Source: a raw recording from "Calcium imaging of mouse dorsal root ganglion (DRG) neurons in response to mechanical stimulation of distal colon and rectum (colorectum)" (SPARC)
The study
The authors remove mouse colorectum with its spinal nerves and T12 to S1 ganglia still attached, keep it in 32–34°C Krebs solution, and image DRG neurons while stimulating the colorectum mechanically and then chemically, to characterize colorectal afferents and locate them among ganglia.

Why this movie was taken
It is one of many recordings surveying ganglia for neurons that respond to colorectal stimuli. This is T12 of a female, 25.9 weeks, saline group (not explained in the record). VGLUT2 sensory neurons express GCaMP6f (brighter when calcium rises); widefield. The stimulus, inferred from the file name, is probably graded distension (15 to 60 mmHg steps); onset times are not recorded. Only a small share of a ganglion's neurons serve the colon. Top: fluorescence as deposited, reduced. Bottom: same field, aligned, each spot's rise over baseline relative to its surroundings (black none, white 4%), lightly smoothed; it hides field-wide changes, and movement, focus shifts or debris can light it up. 175 frames, one in 12 of 2100, over about 35 s (timed from this mouse's other recordings), so brief events can be missed. Scale not recorded. It may be uneventful.

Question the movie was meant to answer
Do any neurons in this ganglion change calcium during the recording, and if so which, when and for how long?

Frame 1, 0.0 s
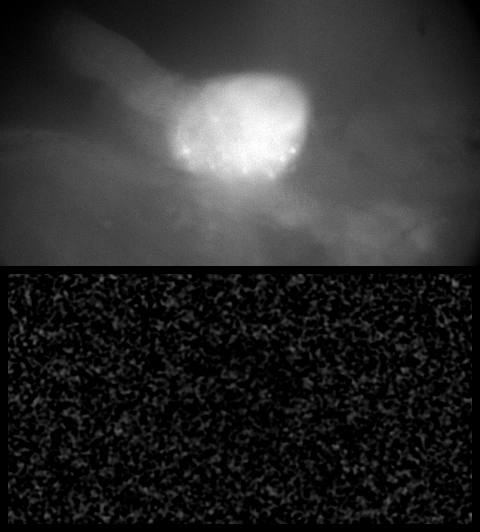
The T12 dorsal root ganglion sits here as a compact, bright mass, packed with sensory cell bodies that express GCaMP6f under VGLUT2 control. A dimmer cord of tissue leaving one end is probably its spinal nerve or root. Each DRG neuron sends one axon branch to a peripheral target and another to the spinal cord. Stretching the colorectal wall opens mechanosensitive channels in afferent endings, and the resulting spikes can invade the soma, where voltage-gated channels admit calcium and GCaMP6f brightens. Graded distension, if that is the stimulus, would test which somata receive such spikes and at what pressure. T12 neurons reach the colon mainly through the splanchnic pathway, and most of their neighbours supply skin, muscle or other viscera, so few or no responders would be expected.

At this moment the ganglion appears to be at rest. Its glow is the summed baseline fluorescence of many overlapping neurons, blurred by widefield imaging. A few somata along the margin opposite the cord stand out, probably through strong expression, superficial position or higher resting calcium; brightness alone does not show firing. The change map holds only fine speckle, equally present outside the ganglion, so no neuron shows a distinguishable calcium rise yet.

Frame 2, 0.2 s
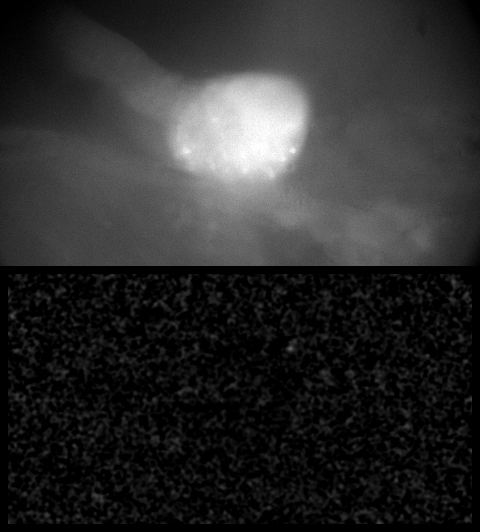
The ganglion remains essentially at rest, with no neuron showing a convincing calcium rise over this fifth of a second. The bright somata along the margin keep their intensity and position, which fits strong expression or high resting calcium better than a new burst of spikes.

One small spot at the ganglion's edge, on the side away from the cord and apart from those bright somata, now stands slightly above the speckle in the change map, where a fainter trace may already have been present. A superficial neuron there could be starting to admit calcium, or still clearing it after earlier spikes. However, the steep brightness step at the ganglion's border means that a tiny shift of the tissue could produce the same signal. A neuron that had fired would be expected to keep a soma-sized glow through several of the next frames, since GCaMP6f in a cell body usually decays over a good fraction of a second or longer. For now it is only a candidate.

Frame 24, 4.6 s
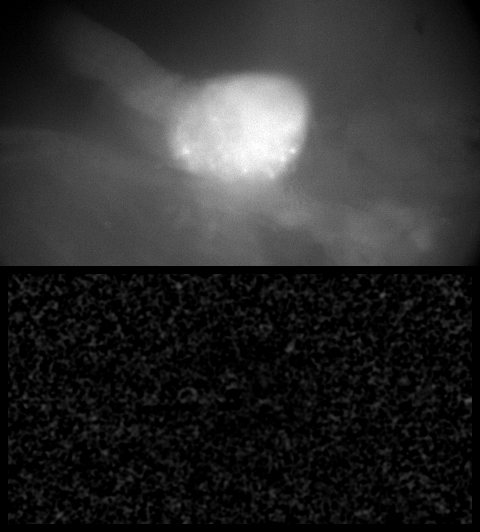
The ganglion stays quiet through these four and a half seconds, with no soma showing a calcium rise that builds up and then decays. The bright somata along the margin hold their intensity, which again suggests strong expression or a steady resting level rather than ongoing bursts.

The candidate at the far edge now looks less like a firing neuron: its signal is faint by 1.0 to 1.6 s, returns by 2.4 s and is a thin, slanted streak at 4.6 s. Repeated weak firing could do this, but slight rocking of the ganglion's bright border is more likely.

A faint ring in the half nearer the cord could suggest calcium in cytoplasm around a nucleus. However, parts of it come and go from 0.2 s onward, and it looks wide beside the distinct somata, so a defocus or optical artefact is more likely. If distension has begun, it has not visibly recruited these neurons.

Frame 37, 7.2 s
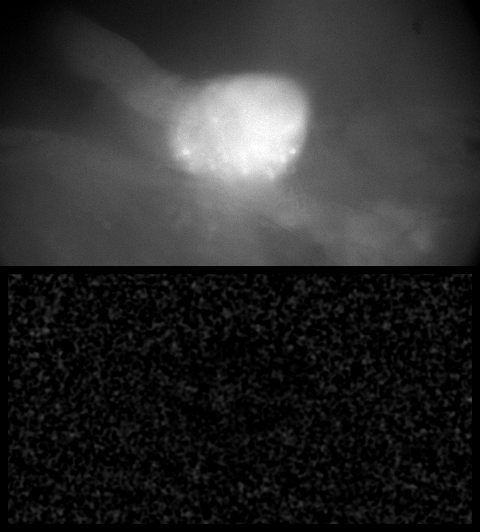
The ganglion remains quiet, and no neuron shows a calcium rise that builds to a clear peak and then decays smoothly. The far-edge candidate is clear at 5.2 to 5.4 s, dips around 6.0 s, returns weakly at 6.4 to 6.8 s and sinks close to the speckle by 7.2 s. A soma firing weakly and on and off could give such a signal. But the ganglion itself shifts slightly between about 5 and 7 s, with opposite brightness changes along different stretches of its border, and the candidate is lost as the tissue settles into the new position. Rocking of the bright border therefore remains the likelier cause.

The ring nearer the cord is gone by about 5.0 s and does not return in this interval, which supports treating it as an artefact. The marginal somata keep their places and look marginally softer at 7.2 s, probably from a small focus shift rather than falling calcium.

Either distension has not started, or its pressure is still below threshold for any colonic afferents here, or none of the neurons in focus serve the colon; the frames cannot separate these.

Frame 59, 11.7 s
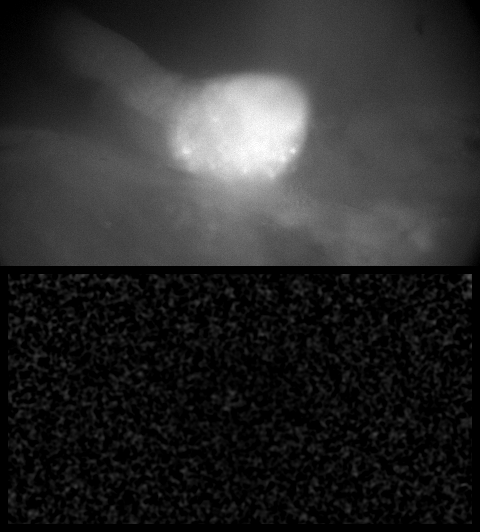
A neuron deep within the ganglion has probably admitted calcium, the first candidate here that lasts. A small, roughly soma-sized spot, well inside the ganglion's border, emerges gradually from about 7 s, is distinct by 8.6 s, is strongest around 9.5 s and stays in the same place, somewhat weaker, through 11.7 s. A single short spike train would lift GCaMP6f within a fraction of a second and then let it fall, so a climb spread over about two seconds and a raised level held for three more fit sparse, continued firing better, with pumps and buffers nearly keeping pace.

The rise is only about 1% over the local glow, far below the map's 4% ceiling, but it is also present in the raw fluorescence. Glow from overlapping neurons would dilute a real response. The slight shift of the ganglion between about 5 and 7 s could have contributed to the spot's appearance, and a slow focus change remains possible, but no other interior spot shows a comparable rise. The far-edge candidate does not regain its earlier strength, and the marginal somata hold steady. One active cell fits sparse colonic supply, but spontaneous firing is equally possible without a stimulus time.

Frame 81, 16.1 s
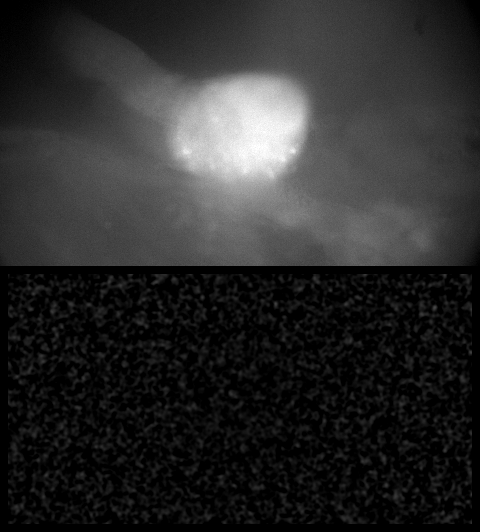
The interior candidate keeps a small calcium load through these four seconds instead of returning to rest, while the rest of the ganglion stays quiet. Its spot weakens after about 11.5 s, flickers near the speckle in single moments, is clear again around 14.9 to 15.3 s and is still faintly present at 16.1 s. Averaged over a second or so, its raw fluorescence never drops back to the level of the first five seconds. A brief burst would have been cleared from a soma well before this, so a neuron firing sparsely, with each small influx partly replacing what membrane pumps, stores and mitochondria remove, is the likelier biological reading. The signal is too weak to resolve separate bursts, and a lasting change of focus at that depth could imitate it.

No other soma lights up, and the bright marginal somata hold steady. A colonic afferent driven strongly by held distension would be expected to raise its calcium much further than this. Without a stimulus time, this does not show that the ganglion lacks colonic neurons.

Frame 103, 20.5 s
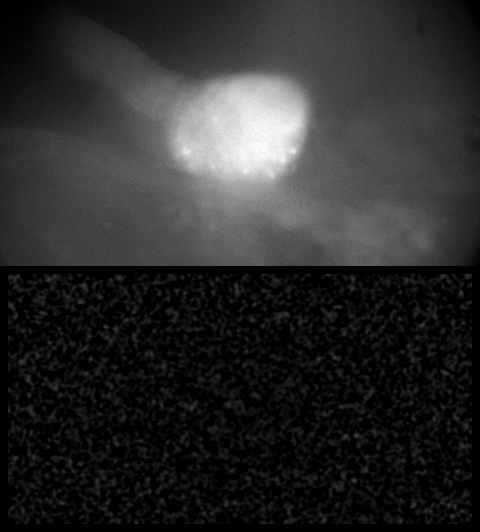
The ganglion stays nearly at rest through these four seconds, with two weak signals that might be sparse firing. The interior candidate sinks close to the speckle around 18 s, then brightens again in the same place from about 19.5 s to the end of the interval. A few more spikes reaching that soma could restore its small calcium load, though the change is under 1% of the local glow.

A second faint patch appears at 19.1 s just inward of the bright marginal somata nearest the cord, holds its place for about half a second and is gone by about 20 s. Its soma-like size and quick fade would suit one or a few spikes, but it rises only about half a percent above its surroundings, which flicker or a small movement near the bright somata could also give. Neither cell builds the strong, lasting rise expected of an afferent driven by held pressure.

The marginal somata show no lasting local rise. If distension is under way by now, it has strongly recruited no neuron in this interval.

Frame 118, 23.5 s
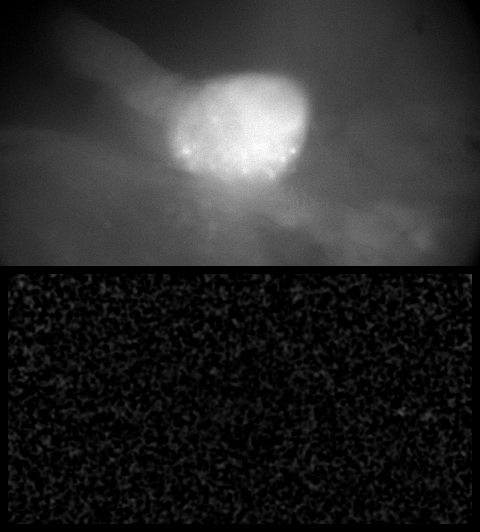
The interior candidate now loses its small calcium load, and the ganglion ends these three seconds with no neuron above rest. Its faint spot is still present through about 22 s and is no longer distinguishable by about 23 s. No matching shift of the ganglion's border accompanies the loss, which favours a local change such as the end of sparse firing followed by calcium clearance, though a focus change at that depth is not excluded. The signal was raised, with ups and downs, for roughly fourteen seconds in all.

The other marks in the change map are a tiny ring just beyond the far border at 22.9 s and a small patch further outside at 23.5 s. Neither lies over the ganglion's cell bodies, so they are better read as dust, noise or drifting material than as neurons admitting calcium. The marginal somata stay bright without a matching local rise, which continues to favour strong expression or steady resting calcium over bursts.

If pressure has been stepped up by now, any other colonic neurons in focus are either still below threshold or firing too few spikes to show through their neighbours' glow. A rise shared by the whole ganglion would be hidden in the map.

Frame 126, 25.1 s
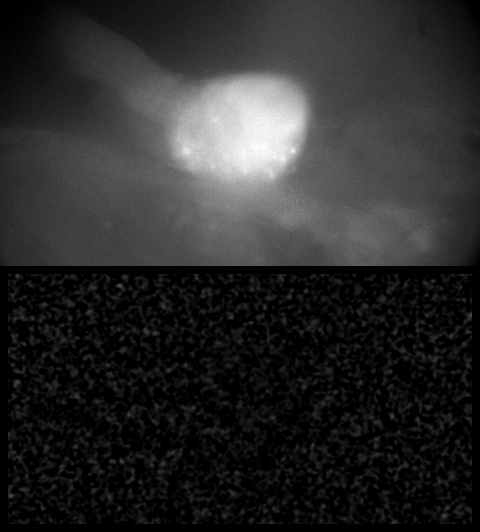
The ganglion stays at resting calcium for another second and a half, and no soma brightens and then decays in place. The faint patches in the change map, such as one beside the cord at 24.1 s and small spots outside the ganglion at 25.1 s, are single-moment flicker away from the packed cell bodies. The bright marginal somata keep their local contrast, so none of them is loading calcium.

The interior candidate stays at its resting level, which fits a cell that has stopped firing. A neuron driven by sustained distension would probably fire repeatedly and hold its calcium up for longer than this interval, so none in focus appears strongly driven now, although weak firing could be lost in the overlapping glow.

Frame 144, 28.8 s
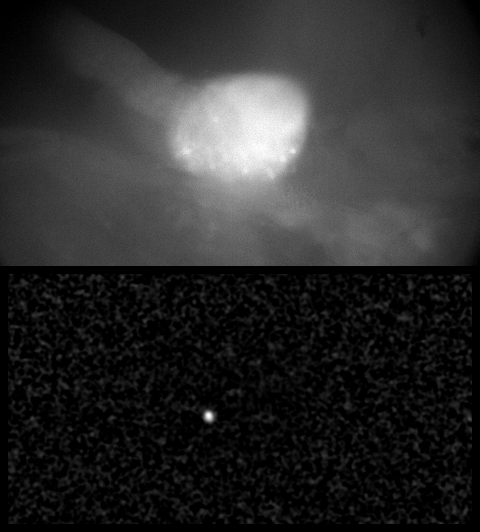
A single neuron in the ganglion now takes up calcium strongly, the first convincing response in this recording. It lies inside the border, in the half nearer the cord and just inward of the bright marginal somata, where the faint patch at 19.1 s also lay. Nothing lasting stands out there through 27.8 s. A compact, soma-sized spot then appears abruptly at 28.2 s, steps up again by 28.4 s, pauses briefly and is still brighter in the same place at 28.8 s, when the map reaches its 4% ceiling.

In the raw fluorescence the soma stands about 3% above its earlier level relative to its surroundings at 28.2 s and about 5% at 28.8 s. GCaMP6f usually peaks within a fraction of a second after a brief burst, so an abrupt start followed by a further climb suggests an initial cluster of spikes and then more, with calcium entering faster than pumps and buffers remove it. Overlapping glow probably dilutes the true rise. Movement or refocusing should also have disturbed the marginal somata, but they show no matching rise.

One cell among silent neighbours fits a colonic afferent passing its pressure threshold, but without a stimulus time, spontaneous firing remains possible. The frames do not yet show a peak or decay.

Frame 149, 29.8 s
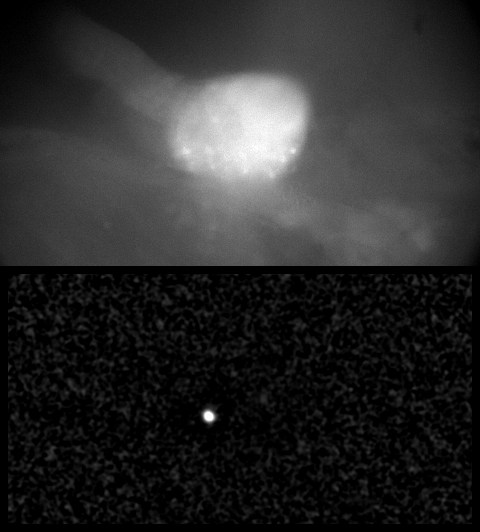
The responding neuron keeps loading calcium. Its spot reaches the map's 4% ceiling around 28.8 to 29.0 s and stays there through 29.8 s, while the saturated core and its faint halo widen. Clipping hides the course in the map, but the raw fluorescence, which is not clipped, goes on climbing from about 5% above its earlier level at 28.8 s to about 9% at 29.8 s. Close to half of the visible rise has therefore come after the abrupt start, and a soma becomes faintly distinct at this place in the raw image.

A single brief burst would usually have begun to fade after more than a second and a half, so spikes probably continue to invade the soma, with entry still exceeding clearance. The broader halo is likely scattered light from a brighter cell, since no neighbour lights up separately. Sustained firing in one neuron would suit a slowly adapting colonic afferent under held distension, but spontaneous discharge remains possible. No decay has begun.

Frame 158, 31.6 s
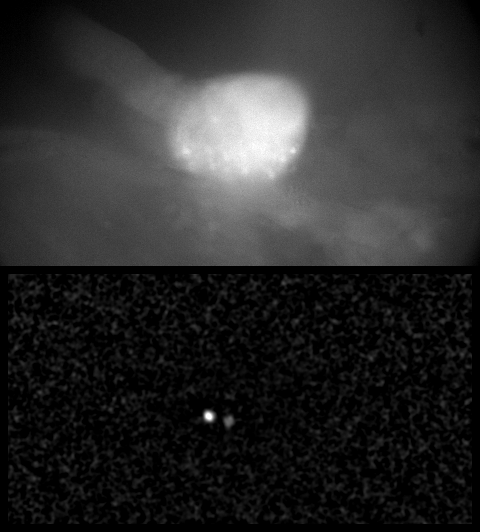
A second neuron now takes up calcium while the first begins to lose some of its load. The newcomer lies slightly deeper in the ganglion, about two soma widths from the first. It is barely detectable at 30.4 s, distinct by 30.6 s, peaks around 31.0 s at roughly two-fifths of the map's ceiling and holds near that level through 31.6 s. Its separate position and later start argue against scattered light from the first cell. Its weaker, broader signal could reflect fewer spikes or a deeper, blurred soma.

The first neuron's raw fluorescence peaks around 30.2 s, nearly 10% above its earlier level, and has fallen by about a quarter by 31.6 s, while its centre stays clipped in the map. In similar DRG recordings GCaMP6f separates spikes arriving at up to 4 per second [PMC6513768], so a soma whose spikes had stopped outright should dim faster than this. Its firing has probably thinned, letting pumps and buffers gain slightly on entry.

Two neighbours active about two seconds apart could be colonic afferents with different thresholds during rising pressure. Independent spontaneous firing, or coupling between neighbouring somata as described in other DRG work, also remains possible.

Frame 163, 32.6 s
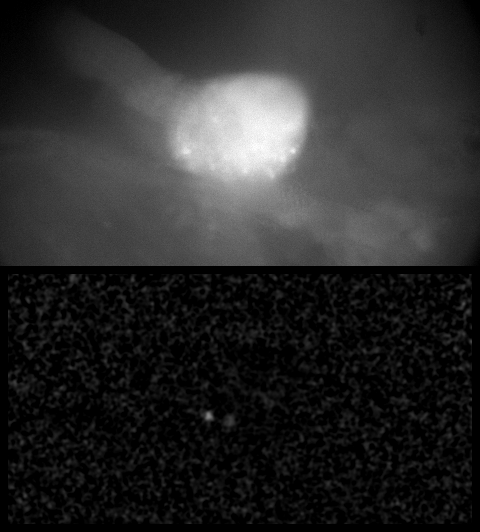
Both responding neurons are now clearing calcium, so spikes have probably stopped or become rare in each. The first neuron's core is still clipped at 31.8 s, comes off the map's ceiling around 32.0 s, then falls smoothly to about half of it by 32.6 s. This is a clear speeding-up after its slow decline since 30.2 s, as expected when continued entry gives way to clearance alone. The second neuron starts its fall at about the same moment and loses a similar fraction, from somewhat over a third of the ceiling at 32.0 s to about a fifth at 32.6 s, still clear of the speckle. Both stay in place and the marginal somata hold steady, which supports calcium clearance by pumps, stores and mitochondria over tissue movement.

The two cells started about two seconds apart but enter this faster fall together. A shared drive that ended or weakened, such as a pressure step being released, could do this, and so could adaptation of their endings or independent bursts that happened to overlap. The first cell's response has lasted over four seconds, the second's about two, and neither is fully back to rest.

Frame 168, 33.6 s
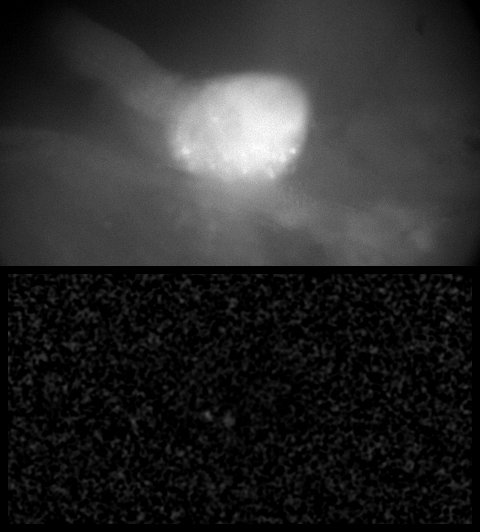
The first neuron goes on clearing its calcium, but more slowly, while the second holds a small residual load. The first cell's signal drops from about half the map's ceiling at 32.6 s to roughly a third or less by 33.2 s, then barely changes through 33.6 s. A fast fall followed by a shallow tail would fit the end of strong spiking, with the remainder pumped out slowly or topped up as mitochondria release calcium they took up earlier; in other work on DRG somata, mitochondria do this after heavy loading. A few continuing spikes could also hold the level up.

The second neuron stays faint but in place, with no clear fall over this second. That weakens my earlier suggestion that both cells shut off together: the second may still be firing sparsely, or its smaller signal may be too close to the speckle to time. No further neuron joins in, and the marginal somata hold steady, so activity remains confined to these two cells.

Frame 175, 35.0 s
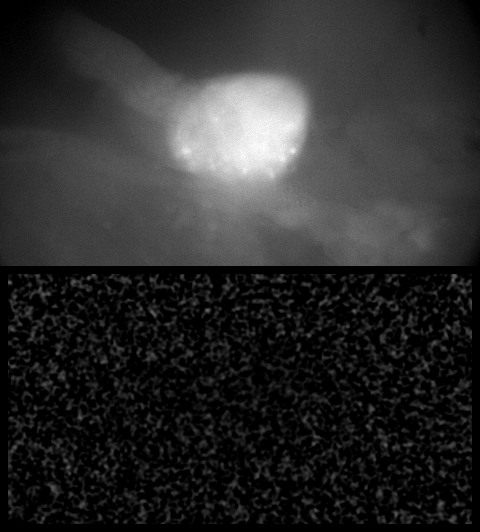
The first neuron probably fires again briefly, while the second goes on clearing its calcium. The first cell's signal climbs from its faint tail at 33.6 s to a modest peak around 34.0 to 34.2 s, about two-fifths of the map's ceiling, and is weaker by 34.8 s. In the raw fluorescence most of this rise comes within one sample, between 33.8 and 34.0 s. Passive pumping would only lower calcium, and so abrupt a step points to a few new spikes more than to slow release from stores, although release could add to it. The tail at 33.6 s thus looks like a pause between bursts. The second cell fades over the same period and is close to the speckle by 34.6 s, so the two are not driven in step here, which further weakens a single shared shut-off.

At 35.0 s neither cell is distinguishable in the map, but speckle is stronger everywhere because the last frame is smoothed less. The raw fluorescence of the first cell is still slightly above its level before the response, so it has not fully returned to rest. The recording thus ends with two convincing responders, active from about 28.2 and 30.4 s; whether they serve the colon remains unknown without stimulus times.

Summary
The T12 ganglion holds packed sensory somata whose peripheral axons carry spikes from their targets. When spikes invade a soma, calcium enters and GCaMP6f brightens; buffers, pumps and stores then return it to rest. For the first 28 s almost every neuron in focus stayed at its resting level. One interior spot brightened by about 1% from 7 to 9 s, stayed faintly raised with ups and downs, and was lost by about 23 s; it was probably a neuron firing sparsely. The bright marginal somata showed no lasting local rise. At 28.2 s one neuron inside the border, in the half nearer the cord, abruptly took up calcium, peaked around 30.2 s at nearly 10% over its earlier level in the raw fluorescence, and stayed at the map's 4% ceiling until about 32 s. A deeper neighbour joined more weakly at 30.4 s. Both fell faster from about 32 s; the first reached about a quarter of the ceiling by 33.2 s and rose again around 34.0 to 34.2 s, while the second faded. Repeated spiking followed by clearance probably explains both.

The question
Yes: two neurons clearly changed calcium. The first was active from about 28.2 s to the end, strongly until about 32 s and with a weaker second rise near 34 s. The second was active from about 30.4 to 34.6 s. The 31.6 s frame shows both as separate, soma-sized spots; the 23.5 s frame shows neither. The interior candidate, from about 8 to 22 s, is a probable but weak third; no other interior spot shows a rise that lasts like this, but a focus change at its depth is not excluded. A faint patch at 19.1 s, in the first neuron's place, may have been a few earlier spikes. The movie answers which, when and for how long fairly clearly, but faint, brief or ganglion-wide events could be missed. It does not show whether distension caused any response.

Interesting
First, the second neuron started about two seconds after its neighbour and responded more weakly. Colonic afferents with different pressure thresholds could do this, as could coupling through satellite glia or chance. In an earlier study with a similar preparation each pressure was held for 5 s, and low-threshold afferents answered every step [PMC6513768]; a single strong episode of about four seconds would fit one step at most, if that protocol was used here. Confidence is high in the delay, low in the cause. Repeated ramps with logged pressure, with and without gap-junction blockers, would test it.

Second, the first neuron rose again near 34 s while its neighbour faded. The step was abrupt, which favours a second burst, perhaps from a changing stimulus, over slow calcium release from stores. I am confident of the rise and moderately sure of its source. All 2100 frames, alongside nerve recording or store depletion, could separate these.

Third, the two responders lie about two soma widths apart. In L6, high-threshold colorectal somata cluster toward the caudal end while other classes spread out [PMC6513768], but two cells are weak evidence for clustering in T12, so confidence is low. Retrograde tracing from the colon, mapped onto responders in many ganglia, would test for clustering and show whether these cells serve the colon.

